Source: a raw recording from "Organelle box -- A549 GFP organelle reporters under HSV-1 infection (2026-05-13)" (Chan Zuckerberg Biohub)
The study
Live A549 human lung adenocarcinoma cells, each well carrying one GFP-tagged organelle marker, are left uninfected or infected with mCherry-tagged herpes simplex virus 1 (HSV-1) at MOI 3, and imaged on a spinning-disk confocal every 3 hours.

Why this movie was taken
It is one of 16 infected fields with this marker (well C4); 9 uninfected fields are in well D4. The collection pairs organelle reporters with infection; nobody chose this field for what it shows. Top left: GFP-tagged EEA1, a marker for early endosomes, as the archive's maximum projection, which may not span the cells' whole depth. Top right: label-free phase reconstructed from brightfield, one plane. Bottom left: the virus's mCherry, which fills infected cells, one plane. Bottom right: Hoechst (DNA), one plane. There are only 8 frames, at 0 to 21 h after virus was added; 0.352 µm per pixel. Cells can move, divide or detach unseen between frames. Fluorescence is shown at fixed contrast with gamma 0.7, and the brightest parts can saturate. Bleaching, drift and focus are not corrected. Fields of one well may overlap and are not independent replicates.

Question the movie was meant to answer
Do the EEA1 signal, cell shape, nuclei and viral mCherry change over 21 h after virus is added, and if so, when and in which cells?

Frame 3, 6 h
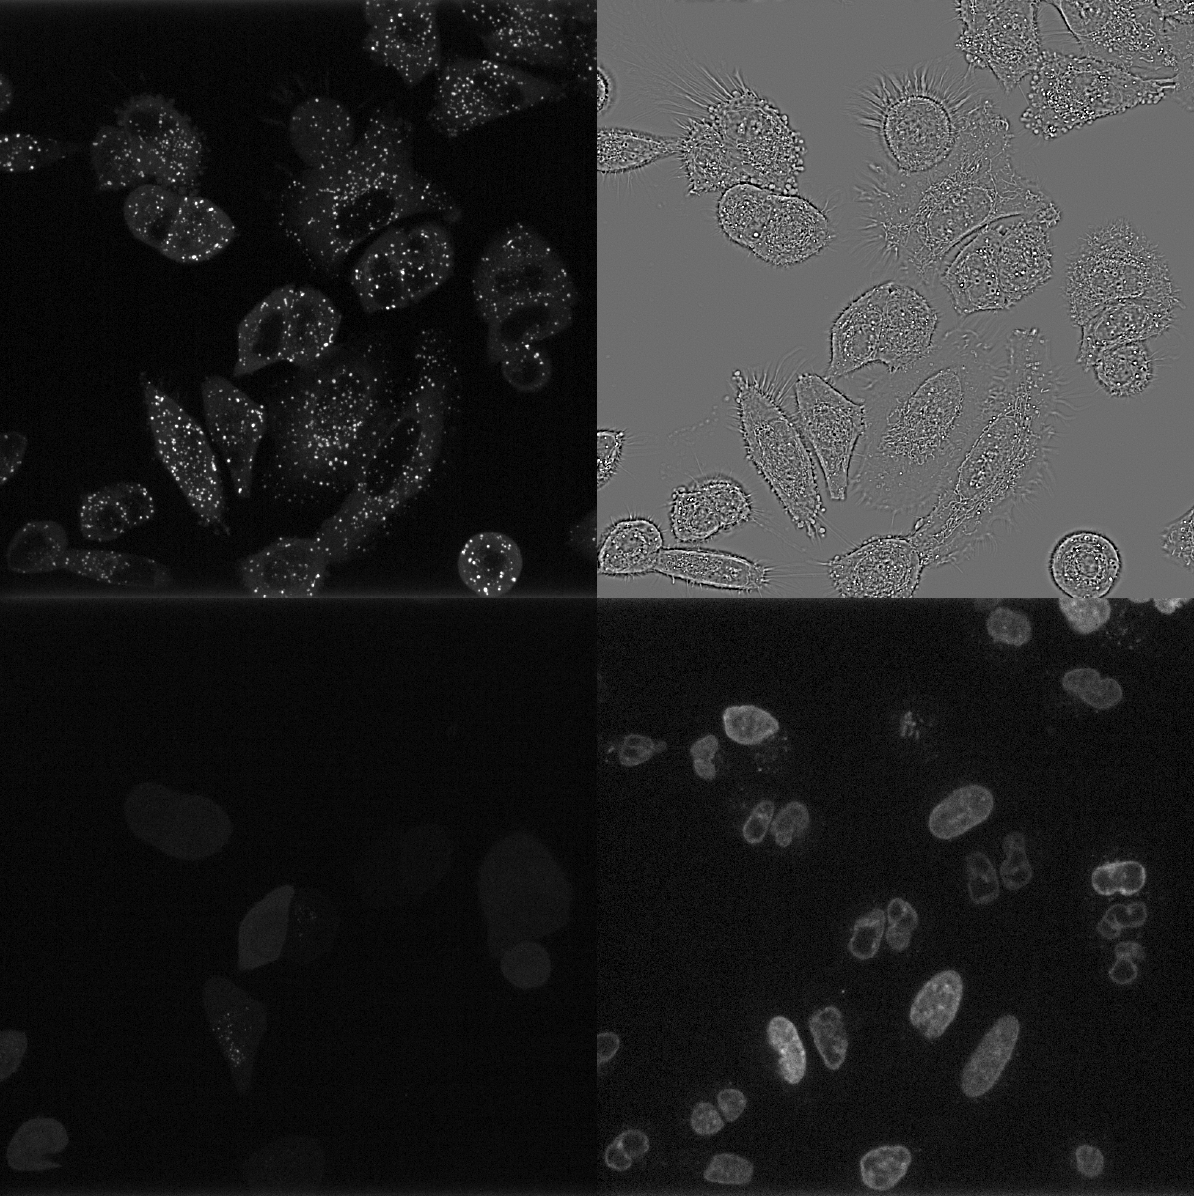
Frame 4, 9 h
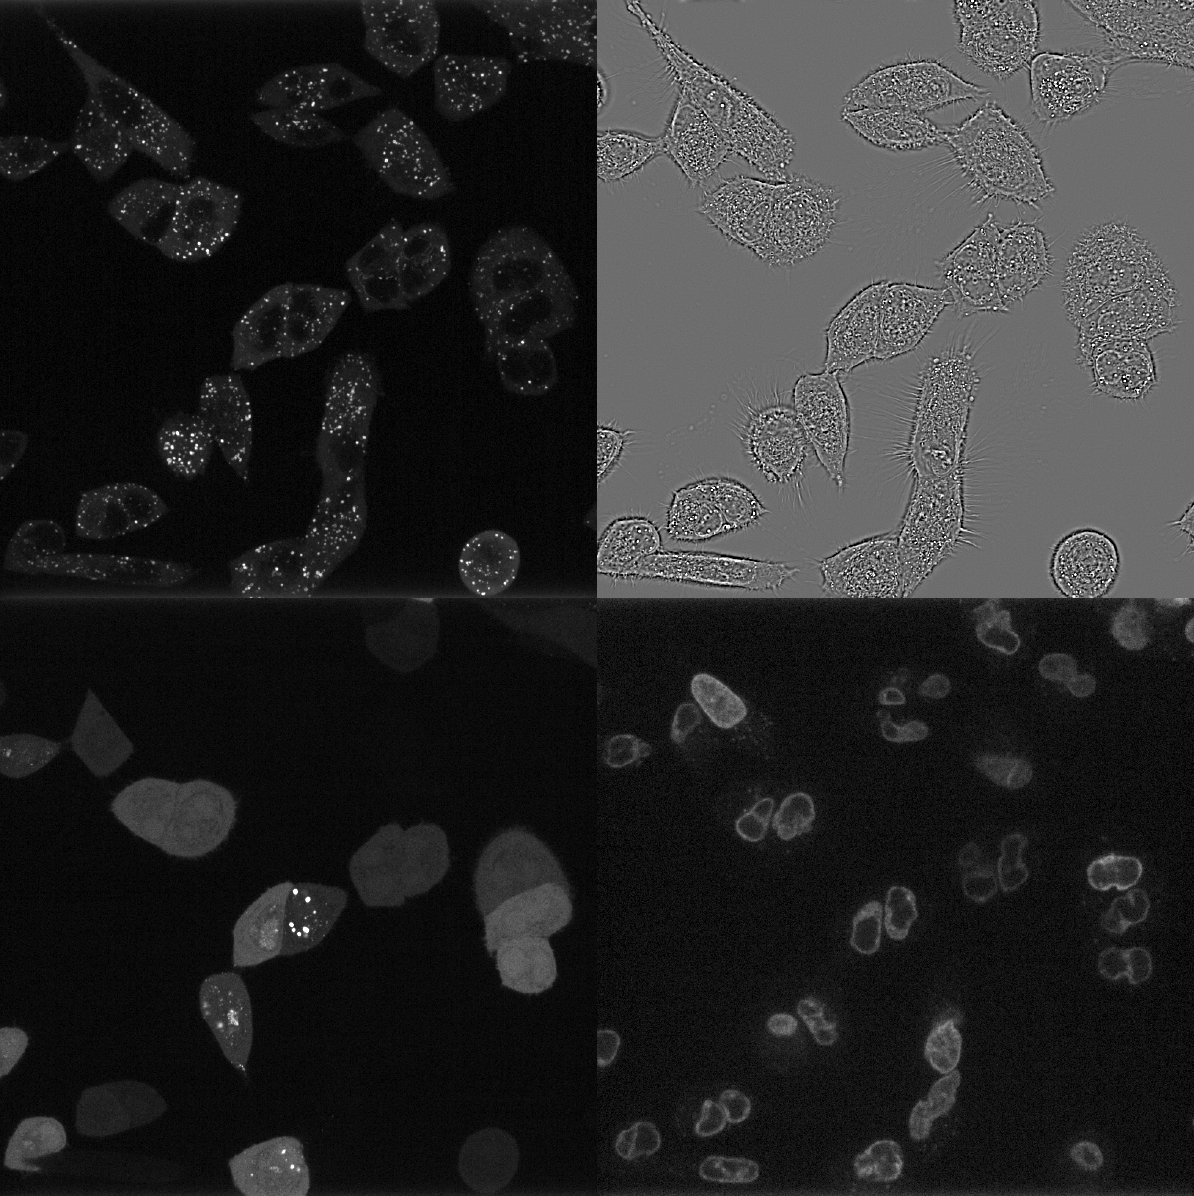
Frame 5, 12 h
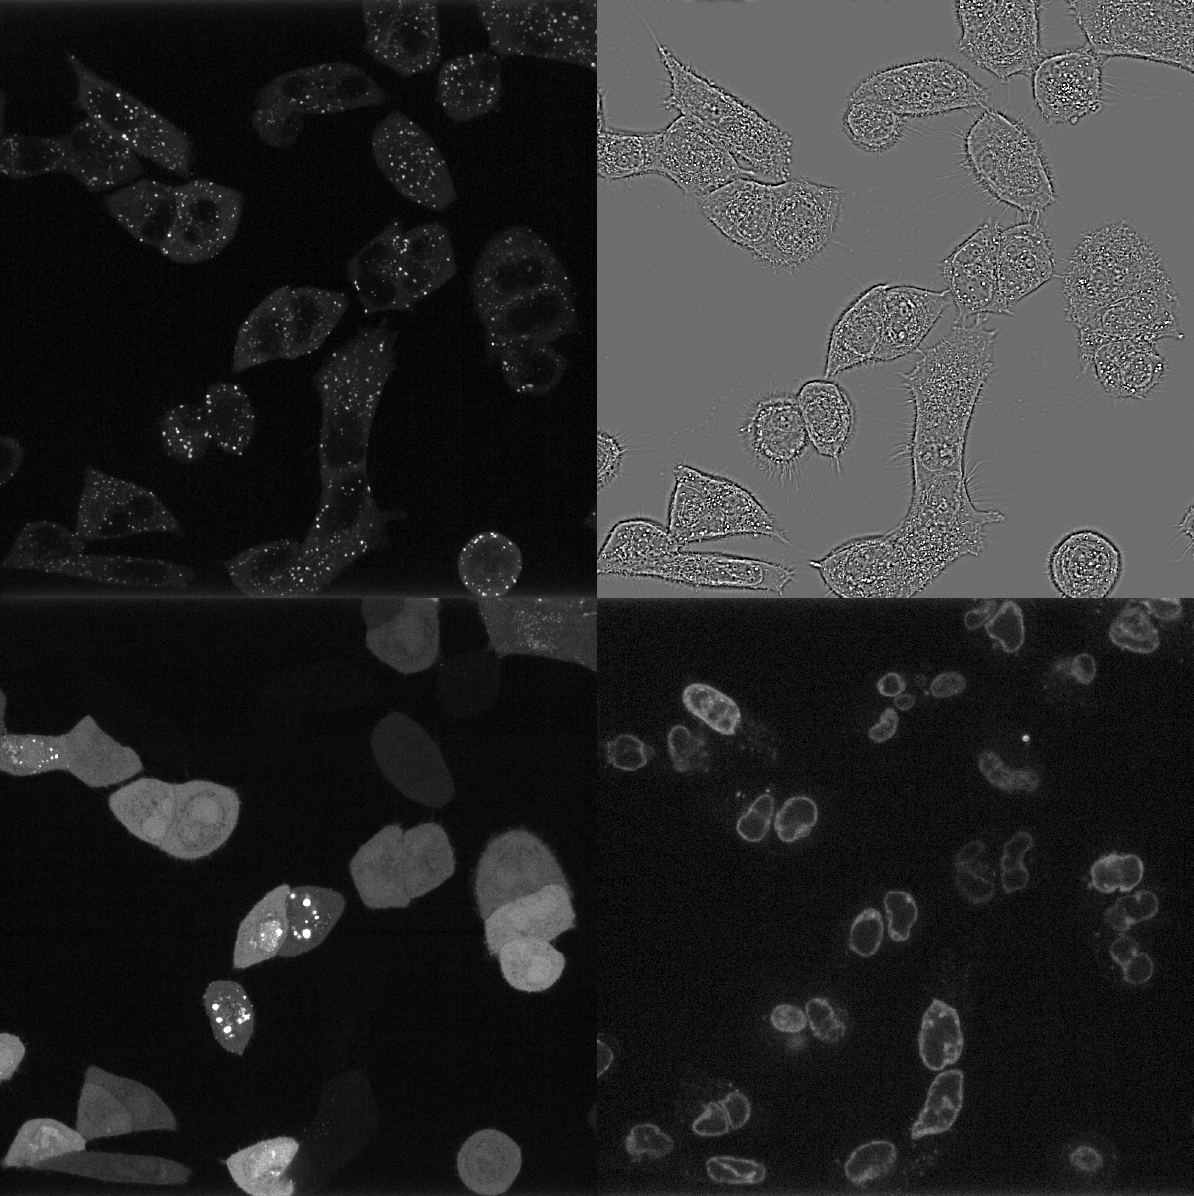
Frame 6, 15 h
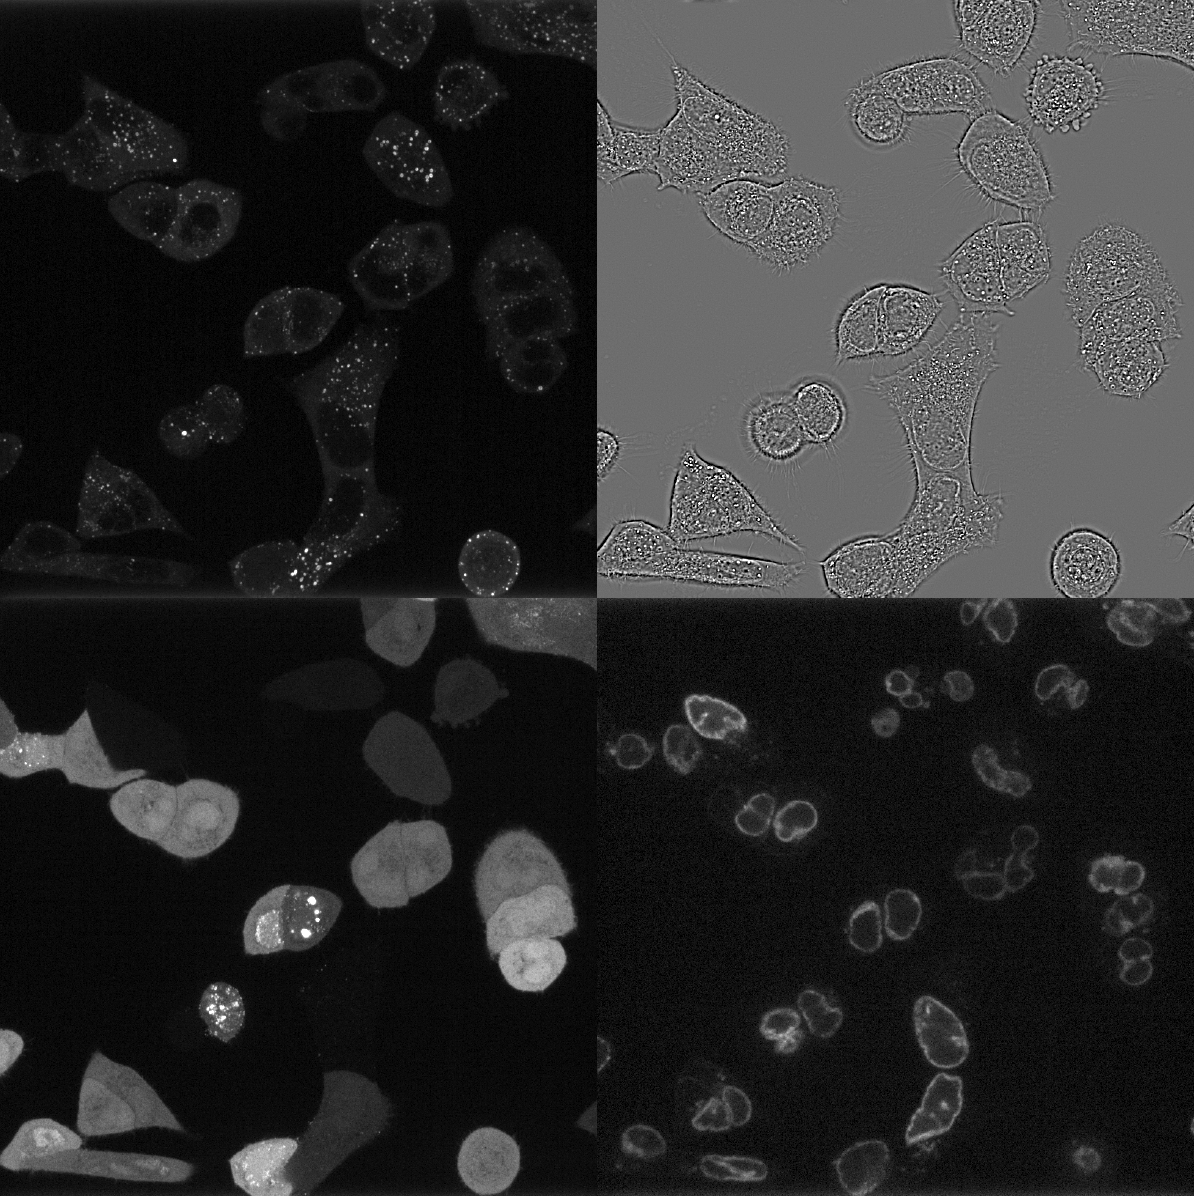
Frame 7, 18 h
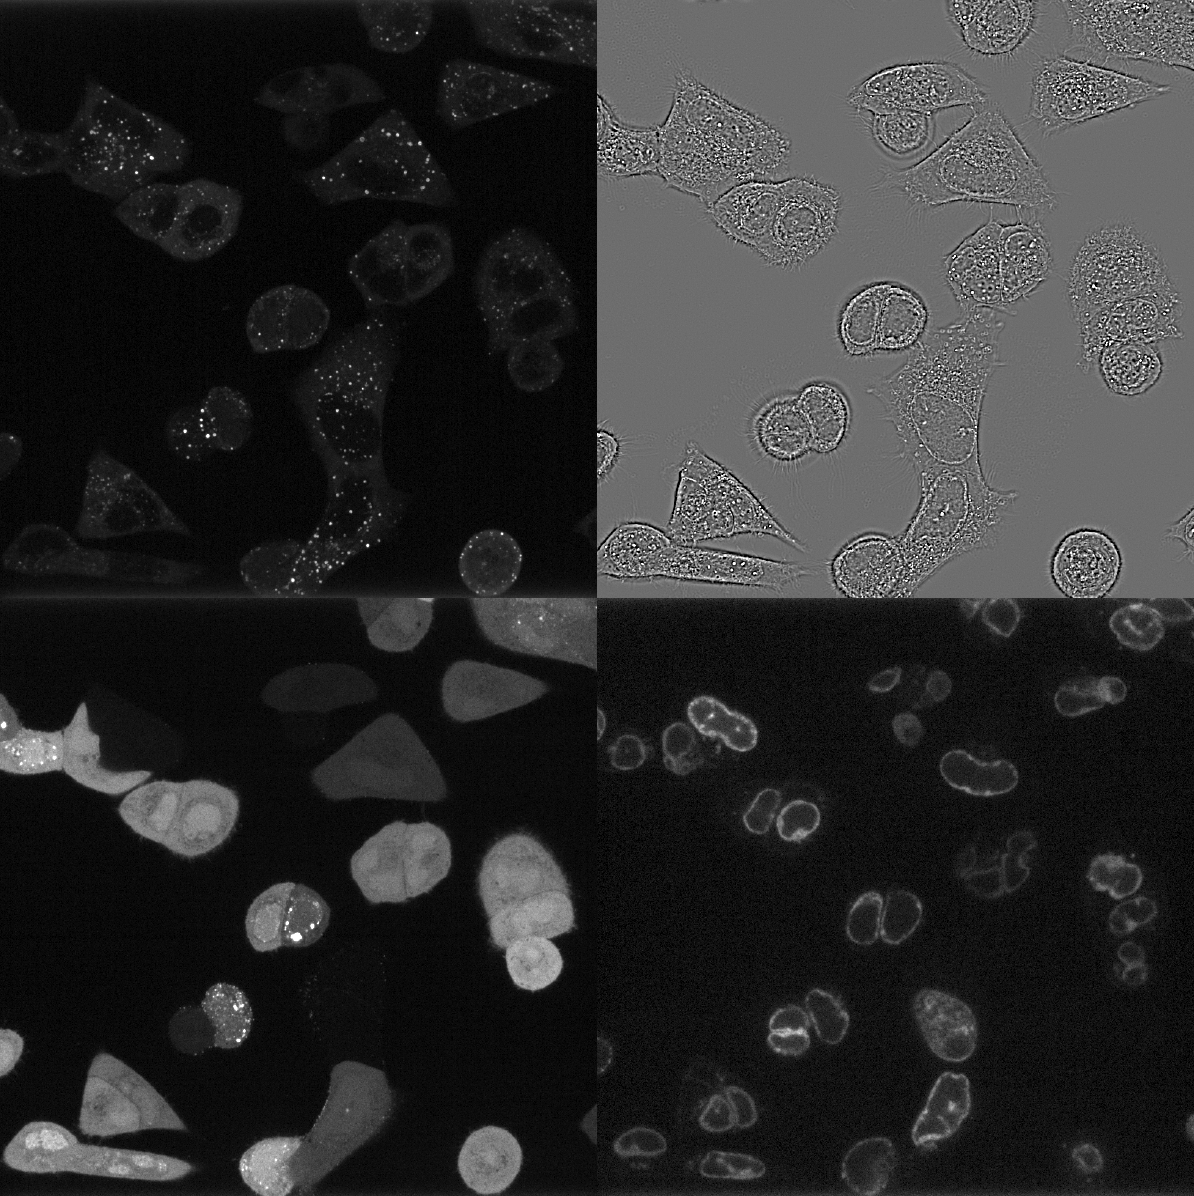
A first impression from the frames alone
Viral mCherry foci grow, persist for hours, then give way to many smaller foci, each time after the cell has rounded. Seen: both cells start with small foci at 6 h that become few and large by 9-12 h. The tapered cell rounds by 12-15 h and has many small foci by 18 h. The central cell rounds at 18 h and has small foci by 21 h. The same order, offset by about 3 h, suggests a staged process rather than random aggregation. Background: some fluorescent tags on an HSV-1 capsid protein aggregate in the nucleus, and viral replication remodels nuclear compartments. Inference: assemblies may coarsen by fusion or growth and then disperse when the nucleus, phosphorylation state or nuclear envelope changes late in infection. Rounding could instead simply move the large foci out of the single imaged plane.

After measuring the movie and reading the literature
Large viral spots fade in some infected cells
In some herpes-infected lung cells the red viral label gathers into a few large spots for hours, and in about half of those cells the large spots have shrunk or gone by the end, but only one cell clearly swapped them for many small spots after rounding and the images cannot show whether the spots really broke up.

The two tests that would settle this claim are a z-stack of the viral mCherry and a count of all focus-bearing cells. The first does not exist here. The second I ran, and it went against the general form of the claim.

What is seen. In this HSV-1-infected A549 well most infected cells fill evenly with mCherry; a minority also carry bright foci. In the right cell of the central pair, specks at 6 h become large nuclear foci, the biggest 3.8 µm² at 9 h and 9.5 at 18 h. The cell is round at 18 h, and at 21 h nothing over 1.6 µm² remains while peaks rise from 22 to 35. That cell fits the first reader's account. The tapered cell fits less well: its biggest blob goes 11.0, 8.2, 2.9, then back to 7.4 µm², which looks like clustered small spots but is not a loss by the detector; the rise in spot number depends on the method; it was retracting while foci grew; and late spots lie mostly at or outside the nuclear edge.

How general is it? Fourteen cells in three fields had a blob of at least 3 µm² before 21 h. By 21 h the largest blob was below half its peak in 4 of 5 round cells and 4 of 9 others, with one more at the cut-off (p about 0.30). Of the four round cells that lost large foci, only the central one gained small ones clearly. Two round cells were round at 6 h, before foci formed. Two spread cells kept enlarging foci. So neither a fixed order nor a dependence on rounding is shown; an order seen in two cells sampled every 3 h is not evidence of staging.

Could the imaging have made it? Yes, in part. mCherry, Hoechst and phase are single planes, and a taller or shifted cell can lose foci from view. The field stays sharp, but local Hoechst sharpness falls between 18 and 21 h in both cells (18.1 to 16.3; 24.2 to 15.4). Against this in the central cell, its nuclear section keeps its size, small spots appear across it, and phase bodies are no longer evident by eye. The diffuse level does not rise. Saturation hides the true brightness of large foci. The mCherry is not projected or averaged over time. I put real break-up in that one cell at about 50%. Fusion, phosphorylation, nuclear-envelope change and egress are all untested.

The record has no paper and does not name the tag. The nearest paper opened, PMC3432071, already describes nuclear aggregates of tagged VP26 from about 6 h, varying by cell and tag. What is left is a live view of their variable late fate; de Oliveira 2008 could not be read and may already show it.

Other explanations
1. Out-of-plane movement as cells round or shift: about 40% as the main cause. For: one plane, 3 h gaps, local sharpness falls at 21 h in both cells. Against: unchanged nuclear section and new small spots in the central cell. Not excluded.

2. Large foci fade while unrelated small ones appear: about 15%. No focus can be followed between frames.

3. Exit from the nucleus: fits the tapered cell's late spots at the nuclear edge and outside; not clearly the central cell. About 15% for the tapered cell.

4. General toxicity or compaction driving both shape and focus loss: about 25% as driver; compatible with 1-3.

5. Saturation, bleaching or field defocus: under 5%. Two spread cells gain saturated pixels to 21 h (150 to 305; 20 to 209) and field sharpness is steady.

6. Virus-controlled staged sequence after rounding: about 10%. Loss occurs in 4 of 9 non-round cells, small foci rise clearly in 1 of 4 round losers, and C_4_1 A and B were round at 6 h, before their foci.

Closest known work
NEAREST, OPENED: PMC3432071, VP26 tagging in HSV-1. Same: large nuclear aggregates of fluorescent viral protein, from about 6 h, in a subset of nuclei (25% at 6 h, 70% at 10 h for one GFP tag), depending on tag, cell type and progression of infection; some large ones seem made of smaller entities. Differs: Vero cells, fixed time points to 12 h; passages read do not follow single aggregates or report dispersal or rounding. Left as new: only the live course of individual cells to 21 h, with variable late loss.

PMC7948757 (opened): rounding as a late HSV-1 stage; live VP26-eYFP; no focus cycle in passages read.
PMC12716837 (opened): nuclear capsid clusters in egress mutants, frozen cells at 16 h.
PMC5977239 (opened): notes nuclear aggregates with earlier tags, reduced but not abolished by monomeric ones.
PMC3394720 (opened): fluorescent-capsid mouse cytomegalovirus; different.
PMC9147375, PMC8123221 (openings only): replication compartments as condensates.
De Oliveira et al. 2008, PMC2346754: not in the open collection, unread; may already show this.

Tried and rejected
- My first draft said that rounded cells lose large foci and flat cells keep them. Counting all 14 cells did not support that as a rule (4/5 vs 4/9, p about 0.30), so it is withdrawn; the two spread cells with growing foci (C_4_4 C, C_4_1 C) are examples only.
- Circular-mask count: masks off-centre and including neighbours; replaced. Low-threshold areas in a check merge spots; not used.
- GFP projection as a z test: GFP not raised at most large foci; in the main movie at 21 h it is higher (45 vs 30) and in two other cases similar or slightly higher, so it is no test.
- Phase at large foci: brighter than shifted positions in most frames (119 vs 108±2 in C_4_4 at 21 h), but main-movie values differ little from the null (112 vs 110±7 at 18 h), so pooled phase contrast is not proof that the central bodies vanished.
- Field defocus: rejected; local shift is not.
- Shape was scored by eye and not blinded. Some circles in a check may include a neighbour's spots. Two cells whose foci were under 3 µm² before 21 h and rising (C_4_4 upper right to 5.2; main left edge to 2.0) were outside the count.

